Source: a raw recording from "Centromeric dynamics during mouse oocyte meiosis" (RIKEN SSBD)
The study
A collection of confocal time-lapses of mouse oocytes in meiosis, on SUMO, PIAS ligases, Sgo2 and PP2A at centromeres, and on centromeric cohesion.

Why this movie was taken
It is one of several recordings of oocytes expressing mNeonGreen-PIAS(dn)-Rec8f-CENP-C, a dominant-negative PIAS tethered to kinetochores through what is, by its name, a cleavable Rec8 fragment; a companion set uses a version named non-cleavable. It was not chosen for what it shows and may be uneventful. Left panel: fluorescence, a maximum projection of 10 planes 2.6 µm apart, so depth is lost; green is mNeonGreen on the fusion, magenta is H2B-mCherry (chromosomes). Right panel: transmitted light, middle plane only. Field 30 µm, 0.119 µm per pixel; 147 frames about 6.02 min apart, 0 to 879 min, with no clock in the frames shown. The stage at the first frame is not recorded. Ten frames are missing and black. Jumps of the whole field are probably the microscope re-centring. Images are smoothed, gamma 0.8, with fixed contrast per channel, so a weak channel can show mostly background; bleaching is uncorrected.

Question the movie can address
Where is the tethered fusion seen over time, if it is visible, and how do the chromosomes behave in an oocyte expressing it?

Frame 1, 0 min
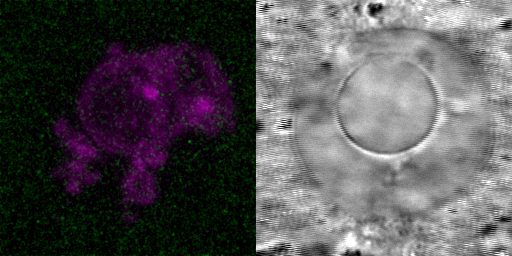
This mouse oocyte is in prophase of meiosis I, with its germinal vesicle (nucleus) intact; whether its arrest has already been released cannot be told from one frame. In transmitted light the nuclear boundary encloses smooth nucleoplasm about 23 µm across and one large, round nucleolus, set against granular cytoplasm. H2B-mCherry shows decondensed chromatin draped around the nucleolus, with arms reaching into the nucleoplasm. The two brightest masses are probably chromocentres, where pericentromeric heterochromatin clusters. Individual bivalents cannot be told apart.

When arrest ends, Cdk1 activation normally breaks down the envelope, the chromosomes condense, and a spindle forms and aligns the bivalents. Separase then cleaves Rec8 cohesin along the arms so homologues part, while Sgo2-PP2A protects centromeric Rec8 until meiosis II. PIAS ligases promote SUMO attachment. The fusion uses CENP-C to bring dominant-negative PIAS to kinetochores, presumably to impair SUMOylation there. Its Rec8 fragment would, by its name, let separase release the PIAS part, and probably mNeonGreen with it, at anaphase.

For now mNeonGreen shows only scattered specks inside and outside the nucleus, with no repeated foci on chromatin, so centromeric fusion is not detectable. It may be scarce, not yet accumulated, or too dim for this contrast. Neither its targeting nor its effect can be judged yet.

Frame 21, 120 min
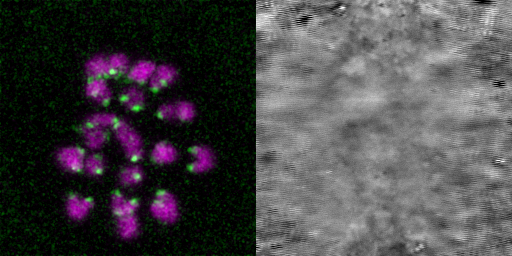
The oocyte has resumed meiosis and reached prometaphase I. The nucleolus had shrunk by 6 min; by 12 min it and the envelope were gone and the chromatin was collapsing into a compact mass. Condensation then resolved it into separate bodies by about 60 min, many with two sets of foci, as expected of bivalents with homologues still joined. The bodies spread apart quickly until then and have mostly rearranged since.

mNeonGreen foci, barely above noise at 12 min, are clear by 18 min, brighten until about 60 min and now mark bivalent ends, so the fusion reaches centromeres. In companion oocytes that break down later, foci also appear within minutes of the nucleolus dissolving. Loading is therefore tied to breakdown: existing protein probably gains access, or CENP-C's affinity for centromeres rises, with continued synthesis perhaps adding to it. The slight dimming since 60 min could be bleaching.

Many outer bivalents point their foci inward and their arms outward. In mouse oocytes, microtubules first form an apolar, spherical spindle and chromosomes spread over its surface [PMC12457643], so an unlabelled spindle is probably assembling. No plate has formed, which is normal this early, so the dominant-negative's effect remains unclear.

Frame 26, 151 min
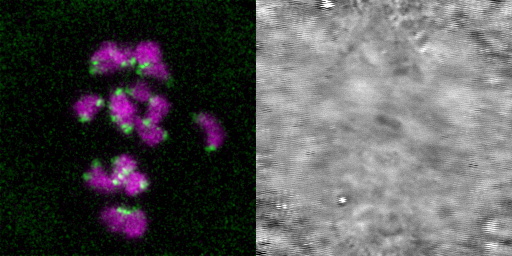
The oocyte is still in prometaphase I, but its bivalents have begun to regroup. They shift only modestly until 132 min. By 138 min a gap separates upper and lower groups, and by 151 min most bivalents sit in a few tight clusters along a narrower, elongated array, with one left off to the side. Some of the apparent merging is overlap in the projection. Microtubules and motors are probably reshaping the array as the unlabelled spindle elongates, but its axis cannot be read yet.

The isolated bivalent changes from a tight C to an open arc, its two centromere ends now about 4 µm apart instead of roughly 2. Its homologues may be coming under opposing pull, though rotation in the projection could look similar. At both extremes of the array, centromeres still tend to face inward, so biorientation is incomplete.

The fusion stays at centromeres, with no clear loss. No plate has formed, which remains normal at this stage, so no dominant-negative effect can be inferred.

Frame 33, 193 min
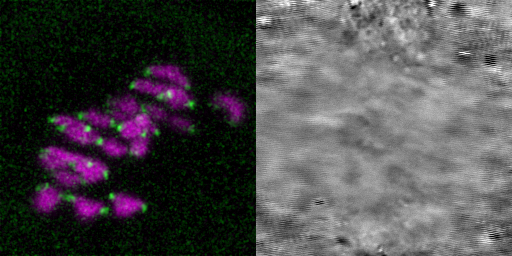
The bivalents are now biorienting, and the spindle is probably becoming bipolar. They stop facing inward and turn parallel, first in the central cluster by about 169 min and across most of the array by 181-187 min. Many now carry mNeonGreen foci at opposite ends, about 4 µm apart where a single bivalent can be traced, so kinetochores of homologues are probably being pulled toward opposite poles while arm cohesion and chiasmata resist. This common direction gives the likely spindle axis, running across the long, oblique band of bivalents.

Congression is incomplete. A rounded bivalent lying poleward at 163-181 min seems to have joined the band by 187 min, and another joined its lower end by 193 min, while one remains well outside. Whether this is the earlier outlier is uncertain, because bodies overlap or leave the imaged volume.

The fusion stays at centromeres and has not prevented biorientation in most bivalents. A subtler effect, such as delay, cannot be judged without controls.

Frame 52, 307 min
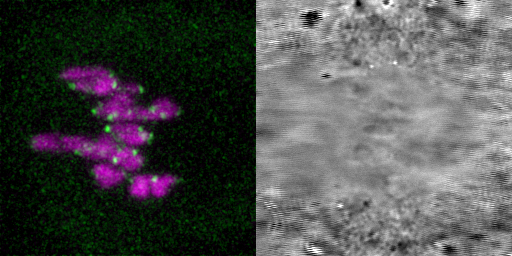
The spindle is now aligning and stretching the bivalents, but they have not settled into a tight metaphase I plate. By 253 min most lie parallel, with mNeonGreen foci at opposite ends. The oblique band has meanwhile shortened and turned more nearly perpendicular to their common axis. Transmitted light supports that axis, showing a smooth, streaked, organelle-poor zone bordered by granular cytoplasm on both sides.

Tension appears strong and uneven. At 253 min one bivalent spans about 7.5 µm between its end foci, against roughly 4 µm earlier, while neighbours stay compact. Opposing kinetochore pull is probably drawing out chromatin still held by arm cohesion and chiasmata. Longer bodies at 271 and 307 min could be bivalents overlapping end to end.

Congression continues one bivalent at a time. One with a focus at each end lies far poleward at 253 min, moves steadily back at 259 and 265 min and reaches the band by about 271 min. On the opposite side, a long body reaches poleward from about 295 min and still does at 307 min. No coordinated homologue separation is visible.

The fusion remains centromeric, its foci dimming gradually, as bleaching could explain. The cytoplasm's faint mNeonGreen-channel signal has crept up since about 190 min, perhaps from continued synthesis or autofluorescence.

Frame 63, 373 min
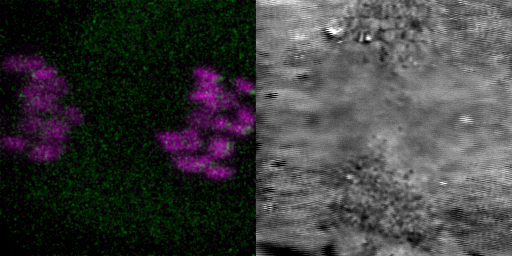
The oocyte has entered anaphase I. Until 361 min the bivalents stayed in a ragged, bowed plate, with one long body extending poleward. By 367 min they are splitting into smaller bodies and the plate has widened along the spindle axis from about 14 to 17.5 µm, with one body isolated where the long one had pointed. Homologues have probably been released by separase cutting arm Rec8. By 373 min two groups lie about 20 µm apart; so large a move in about 6 min suggests that the spindle elongated as well. The long body was probably a bivalent displaced toward one pole. If so, the checkpoint did not wait for it, consistent with reports that meiosis I in mouse oocytes is unaffected by rare misaligned bivalents [PMC3898714].

mNeonGreen foci are still clear at 367 min, after splitting began, then drop sharply by 373 min, when only a few remain at the poleward edge of one group. This cannot be read simply as separase cutting the fusion's Rec8 linker: H2B dims in the same frame, and oocytes with the non-cleavable version show a similar dip as their chromosomes move apart. Motion or depth therefore probably contributes.

Tethered PIAS(dn) did not block homologue separation. No chromosome lies isolated midway, but overlap and field edges prevent judging segregation accuracy.

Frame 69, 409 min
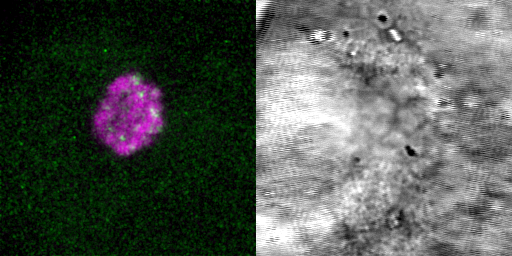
The oocyte is completing anaphase I and moving toward the MI-MII transition. The one chromosome set still in view gathers from separate, spread bodies at 373 min into a compact cluster by 385 min, then a rounded, partly hollow mass about 9 µm across by 391-397 min. Falling Cdk1 activity and chromosome clustering at the spindle pole probably drive this. The other set leaves the imaged volume. At 379-385 min the cytoplasm, outlined by its faint mNeonGreen signal, tapers toward where that set went, while the retained set lies in the broader part. This fits a cleavage furrow pinching off a polar body and makes the retained set probably the egg's, though no complete polar body is seen.

At 379-385 min the centromeric foci line the poleward edge, as expected of chromosomes pulled by their kinetochores. They later spread over the mass, suggesting it turned toward an end-on view.

The foci recover by 385-397 min to roughly 80% of their brightness before anaphase. Two oocytes with the non-cleavable version recover to about 70-80%, whereas two others with this cleavable one stay near 30%. Most fusion has therefore probably remained on these centromeres. Inefficient or locally blocked cleavage fits best; quick rebinding is possible but would have to act within minutes.

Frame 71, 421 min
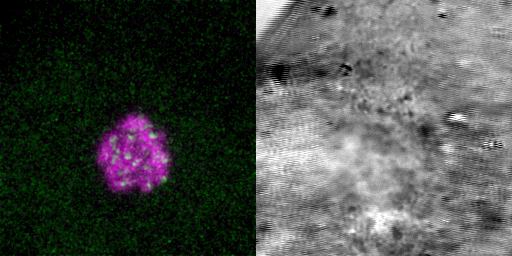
The chromosome set still in view stays condensed about 50 minutes after homologues parted, as expected between meiosis I and II, when mouse oocytes normally skip nuclear reformation and DNA replication. H2B-mCherry shows a mass still roughly 9 µm across with no smooth nuclear outline. Its hollow centre is less obvious and its edge turns lobed, with a notch by 421 min. The chromosomes may be loosening slightly as microtubules reorganise into a meiosis II spindle, but a turning mass would look similar. Its overall displacement is partly shared by the cell edge, so it is not clear chromosome transport.

Centromeres remain visible as mNeonGreen foci dispersed across the mass, about as bright as just after anaphase. Separase therefore did not strip most of the fusion from them. Inefficient cleavage, or protection of the Rec8 linker by centromeric Sgo2-PP2A, could explain this, but both are guesses; protection would have to vary, because two companion oocytes with the same fusion lost most of their signal. Sister-chromatid cohesion cannot be judged yet.

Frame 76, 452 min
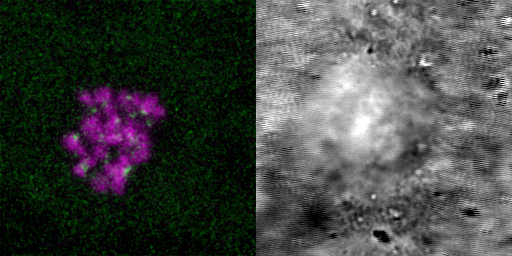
The oocyte is now probably in prometaphase II: its compact chromosome set is opening into separate bodies as a meiosis II spindle assembles. The H2B-mCherry mass stays about 9 µm across until 433 min, with shallow notches. Lobes and gaps deepen by 440-446 min, and by 452 min knobbly bodies spread over about 12 µm. This growth favours true loosening over the simple turning I allowed for earlier. Microtubules and motors are probably pushing the chromosomes apart.

Transmitted light supports this, as a smooth, organelle-poor zone becomes clearer around the chromosomes, with granular cytoplasm above and below. Such a broad zone makes this set more likely the egg's than a polar body's, though that is unproven. Its poles cannot be read, and no plate has formed.

mNeonGreen foci remain on chromatin, but fewer stand out at 452 min; spreading in depth or bleaching could explain that. Most bodies are probably dyads, but overlap prevents testing whether all sisters remain joined.

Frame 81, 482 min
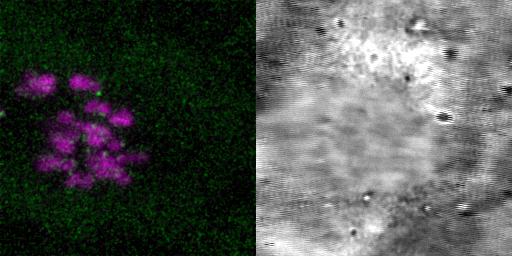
The meiosis II spindle is now spreading and orienting the chromosomes, so the oocyte is well into prometaphase II. The compact set breaks up quickly, from about 12 µm across at 452 min to roughly 20 µm by 464 min, with clear gaps between bodies. Spread then stops growing and rearrangement dominates. By 476-482 min many bodies lie nearly parallel, along a smooth, faintly streaked zone bordered by granular cytoplasm on both sides. Microtubules are probably aligning them with the spindle axis, but they remain scattered and no plate has formed.

The outlying body at 464 min has mNeonGreen near its middle and chromatin on both sides, as expected of a dyad: mouse centromeres are near chromosome ends, so sisters joined there extend outward in opposite directions. Some sister cohesion has therefore probably survived anaphase I. Premature separation elsewhere cannot be excluded, since bodies overlap and some cross the field edge.

The fusion stays centromeric, but its foci dim by about a quarter while the chromosomes scatter. Oocytes with the non-cleavable version dim at the same step, so cleavage need not be the cause. Sister kinetochores moving apart to face opposite poles would halve each focus; spreading in depth could also contribute.

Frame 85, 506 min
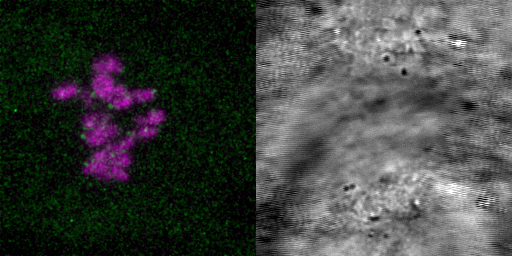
The meiosis II spindle is now gathering the chromosomes toward its middle, so congression is under way but no tight metaphase II plate has formed. Their spread along the likely spindle axis shrinks from about 19 µm at 488 min to about 13 µm at 506 min. Bodies lying toward either pole at 488-494 min mostly join or approach a ragged band across a smooth, streaked, organelle-poor zone. Kinetochore-microtubule attachments and motors probably drive this, though some bodies may have left the imaged volume. One body still lies to one side.

mNeonGreen foci stand out on more bodies at 494 min but are faint again by 506 min, so this is fluctuation, probably from depth or noise, around a level now only modestly above background. The fusion is still centromeric. Some outliers at 494 min show one focus near their inward end. These could be single chromatids or dyads seen edge-on, so sister cohesion remains uncertain. A separate body appears only at 494 min, near the field edge; it could be polar body chromatin or a stray chromosome.

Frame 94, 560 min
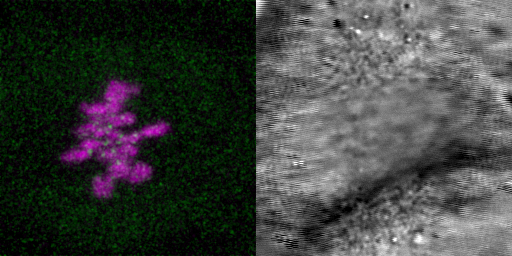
The meiosis II spindle has now aligned most chromosomes into a ragged, metaphase II-like plate. Congression is fastest early: the side body at 506 min seems to have joined the band by 518 min, and spread along the axis falls from about 13 to 10 µm. It then changes little until 554 min. Bodies lie increasingly parallel within a smooth zone flanked by granular cytoplasm, so the spindle is probably bipolar.

By 560 min many mNeonGreen foci occupy the middle of the band, with chromatin extending toward both poles. Dyads whose sisters remain joined at their near-terminal centromeres would look like this, so the tethered PIAS(dn) has probably not caused wholesale loss of centromeric cohesion. Two rods protruding on opposite sides restore the spread to about 13 µm. They could be splayed arms, off-plate dyads or single chromatids; overlap prevents telling.

No coordinated sister separation is visible, consistent with the metaphase II arrest normal in unfertilised mouse eggs, though arrest is not yet established.

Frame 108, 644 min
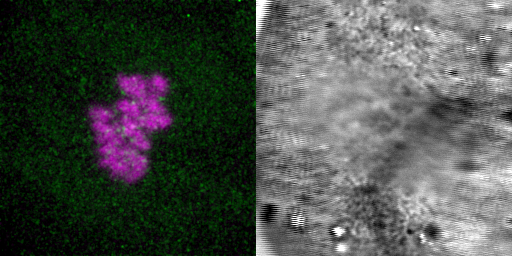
The egg is holding a ragged, metaphase II-like plate, with chromosomes still shifting inside an apparently bipolar spindle. Rods and a rounded body project from the band at 566-590 min, without the two long opposite rods of 560 min. At 602 min two bodies lie off the band toward the same pole, and by 608 min they appear to have rejoined it. At 626 min another projects toward the opposite pole, and by 644 min the band is compact, about 10 µm along the likely axis against up to 14 µm at 602 min. Unequal or changing kinetochore pull could cause these brief excursions, though spindle tilt may contribute.

A cleft in the band at 614-638 min largely closes by 644 min, so it was not anaphase; a tilted, ring-like plate could look this way. With no lasting sister separation about 270 min after homologues parted, metaphase II arrest, normally maintained by Emi2 inhibiting the APC/C, becomes more likely.

mNeonGreen foci persist mainly within the band. This still argues against wholesale cohesion loss, but overlap could hide a few single chromatids. Chromatin glimpsed at the field edge at 590-608 min could belong to the polar body.

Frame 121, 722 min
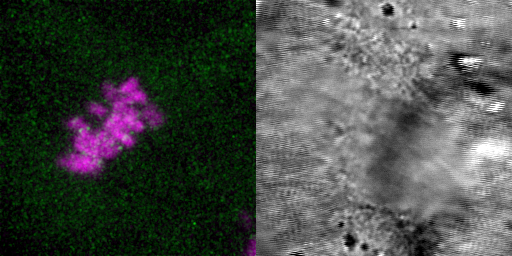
The egg is still holding its metaphase II-like plate about 350 min after homologues parted, strengthening the case for arrest. The plate changes shape repeatedly without dividing: rods extend poleward at 656 and 686 min, widening it to about 12 µm, yet the band is narrower at 668 and 698 min. Kinetochore pull, arm movements or rotation could cause this. The band lies more obliquely from 704 min, reaching a tilt of about 45° by 722 min against about 20° at 692-698 min. The spindle may have turned within the egg, though projecting rods make this angle fluctuate.

Some protruding bodies, including those at 686 and 722 min, have mNeonGreen foci near their inward ends and H2B extending outward. This favours splayed arms of dyads whose centromeres remain at the plate, though single chromatids are possible. The fusion remains centromeric but faint.

Separate chromatin returns at the field edge from 668-674 min, clear from 686 min and roughly 17-20 µm from the plate, with a second piece by 698-710 min. It is probably polar body chromatin, though stray chromosomes cannot be excluded.

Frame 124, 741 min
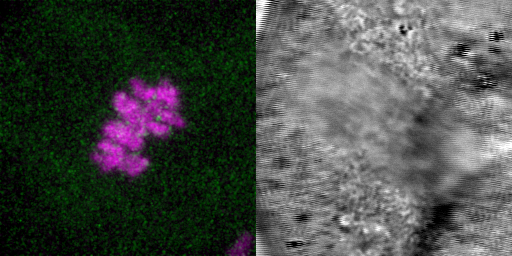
The egg is still holding its metaphase II-like plate about 370 min after homologues parted, with individual chromosomes shifting without coordinated sister separation. Rods extend toward both poles at 728 min, then are drawn in or turn out of view, and spread along the likely spindle axis falls from roughly 10-11 to 8-9 µm by 741 min. A small body separate from the band at 735 min is no longer distinct by then, so it may have rejoined. Unequal kinetochore pull and moving arms probably cause this, though tilt could contribute.

In transmitted light, the smooth, streaked zone now runs obliquely across the band, flanked by granular cytoplasm, supporting the spindle rotation suggested earlier.

A few mNeonGreen foci remain within the band, some between chromatin lobes pointing to opposite poles, as expected of joined dyads. They are too faint and overlapped to count sister pairs. The separate chromatin, probably the polar body's, remains condensed about 18 µm from the plate.

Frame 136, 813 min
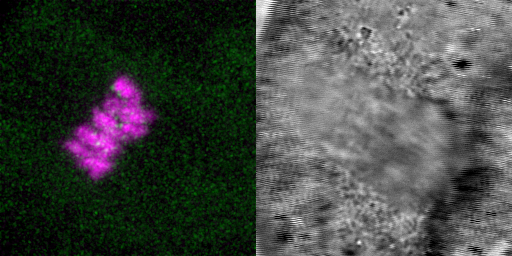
The egg is still holding its metaphase II-like plate about 440 min after homologues parted, with no coordinated sister separation, so arrest remains the best reading. Spread along the likely spindle axis is roughly 9 µm at 777 min, 6-7 µm at 789 min, 8-9 µm at 801 min, then narrow again by 813 min, so this is fluctuation rather than steady tightening.

One excursion differs from splayed arms. A small body projects toward one pole from the same part of the plate at 777, 783, 795 and 801 min, tucked in at 789 min and no longer distinct by 813 min. At 777 and 801 min a mNeonGreen focus sits at its outward tip with chromatin trailing back to the plate, suggesting that its kinetochore leads; no such focus is clear at 783 or 795 min. The recurring position makes a single body likely. It could be a dyad temporarily pulled off-centre or a prematurely separated chromatid; overlap prevents telling. Either way its displacement was probably reversible.

The fusion stays on chromatin but is faint. The probable polar body chromatin leaves view after 765 min; its fate is unknown.

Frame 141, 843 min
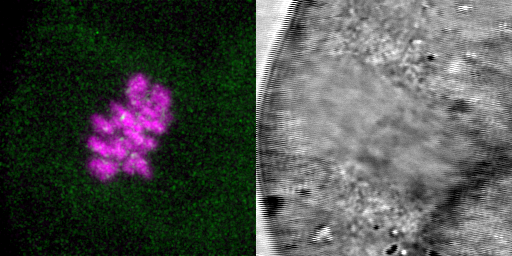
The egg is still holding its metaphase II-like plate about 470 min after homologues parted, with no coordinated sister separation. Spread along the likely spindle axis is roughly 6-7 µm at 813 min, widens to about 8-9 µm by 825 min, then stays similar as gaps between chromosome lobes become clearer. A rod reaching toward one pole at 819 min has mNeonGreen near its inward end and is no longer distinct by 825 min, so moving arms or changing tension are more likely than a chromosome leaving the plate.

By 843 min several lobes point toward opposite poles, with foci between some of them, as expected of dyads joined at their centromeres. At one end of the plate two bodies diverge, perhaps splayed sister arms, though overlap prevents proving they are sisters. The fusion is still detectable at centromeres, without evidence of wholesale cohesion loss.

Transmitted light shows the smooth, streaked zone still crossing the plate, and the egg's edge lies about 10 µm from the chromosomes, so the spindle probably remains near the cortex.

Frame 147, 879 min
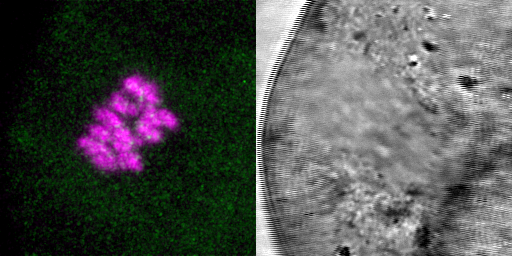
The egg ends the recording still holding a metaphase II-like plate, about 505 min after homologues parted, with no coordinated sister separation. Metaphase II arrest, as expected without fertilisation, remains the best reading.

Chromosomes keep shifting within the plate. From 849 to 867 min one rod reaches toward the pole nearer the egg's edge; by 873 min it lies alongside its neighbours. At 867 min a mNeonGreen focus sits toward its inward end, so it is more likely a dyad arm than a chromatid led poleward by its kinetochore. A gap inside the plate at 879 min fits loose packing or a tilted ring. Spread along the spindle axis stays near 8-9 µm.

Faint fusion foci persist on chromatin, so lasting loss after anaphase I never became evident. This oocyte completed homologue separation and probably kept much sister cohesion, but subtle PIAS(dn) effects, such as misalignment or a few single chromatids, would need controls and chromosome counts.

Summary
In oocyte meiosis, spindle pull acts against cohesion: arm cohesion holds homologues together until anaphase I, and protected centromeric cohesion holds sisters until anaphase II. This oocyte began in prophase. By 12 min its nuclear envelope was gone, by 18 min mNeonGreen foci clearly marked chromatin, and by 60 min bivalents had resolved. They regrouped from about 138 min, and most were biorienting by 181-193 min, with foci at opposite ends. A stretched, ragged plate persisted until bivalents began to split between 361 and 367 min, presumably when separase cut arm Rec8; two groups lay about 20 µm apart by 373 min.

The cytoplasm tapered toward the departing set at 379-385 min, as if a furrow were pinching off a polar body. The set still in view clustered by 385-397 min without forming a visible nucleus, then reopened by 452 min, probably as a second spindle assembled. Chromosomes scattered over about 20 µm by 464 min, congressed from 488 min and formed a ragged plate by 560 min. That plate fluctuated until 879 min without coordinated sister separation, so metaphase II arrest is likely. The smooth zone's changing angle suggests that the spindle rotated.

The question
The movie answers this partly. The fusion is not detectable on chromatin at 0 min. It marks centromeres clearly from 18 min, just after envelope breakdown, and brightens until about 60 min. Foci nearly vanish at 373 min, six minutes after homologues begin to part, then return by 385-397 min to roughly 80% of their brightness before anaphase. They dim further as chromosomes scatter in prometaphase II and stay faint to 879 min. The brief dip also occurs with the non-cleavable fusion, so it does not report cleavage. Unlike two other oocytes with the cleavable fusion, which kept only about 30%, this one shows little lasting release at anaphase I.

Chromosomes biorient, homologues separate (361-373 min), and an apparent metaphase II plate holds (560-879 min). Foci within the band argue against wholesale sister separation. Anaphase I began about 350 min after foci appeared, against about 350-470 min in four companion oocytes, but none of these lacks tethered PIAS(dn). One oocyte viewed in projection cannot reveal whether PIAS(dn) altered timing, alignment, segregation accuracy or individual sister pairs.

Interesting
1. This oocyte kept its foci through anaphase I much as two non-cleavable ones did (about 70-80%). Separase may have cut few linkers here, or centromeric protection may have spared them. Rebinding is less likely: in one companion, partial recovery took about 100 min. The cytoplasmic mNeonGreen signal rises from about 190 min, well before anaphase, so it need not be released fusion. Confidence is moderate for retention, low for its cause, since two oocytes per group were compared from gamma-adjusted images. Test with a separate CENP-C-end tag, a separase sensor, photobleaching and more oocytes.

2. Homologues separate from a ragged plate, with a long body displaced toward one pole through 361 min and one body isolated on that side at 367 min. The checkpoint may have tolerated a misaligned bivalent, as reported for rare ones in mouse oocytes [PMC3898714], or overlapping bivalents may mimic it. Confidence is moderate. Test with Mad2 imaging, kinetochore tracking and oocytes without the fusion.

3. Between 777 and 801 min a body repeatedly projects toward one pole, with its focus leading at 777 and 801 min, unlike rods whose foci lie inward. It could be a prematurely separated chromatid or an off-centre dyad. Confidence is low. Test with chromosome spreads, centromere counts and three-dimensional tracking.

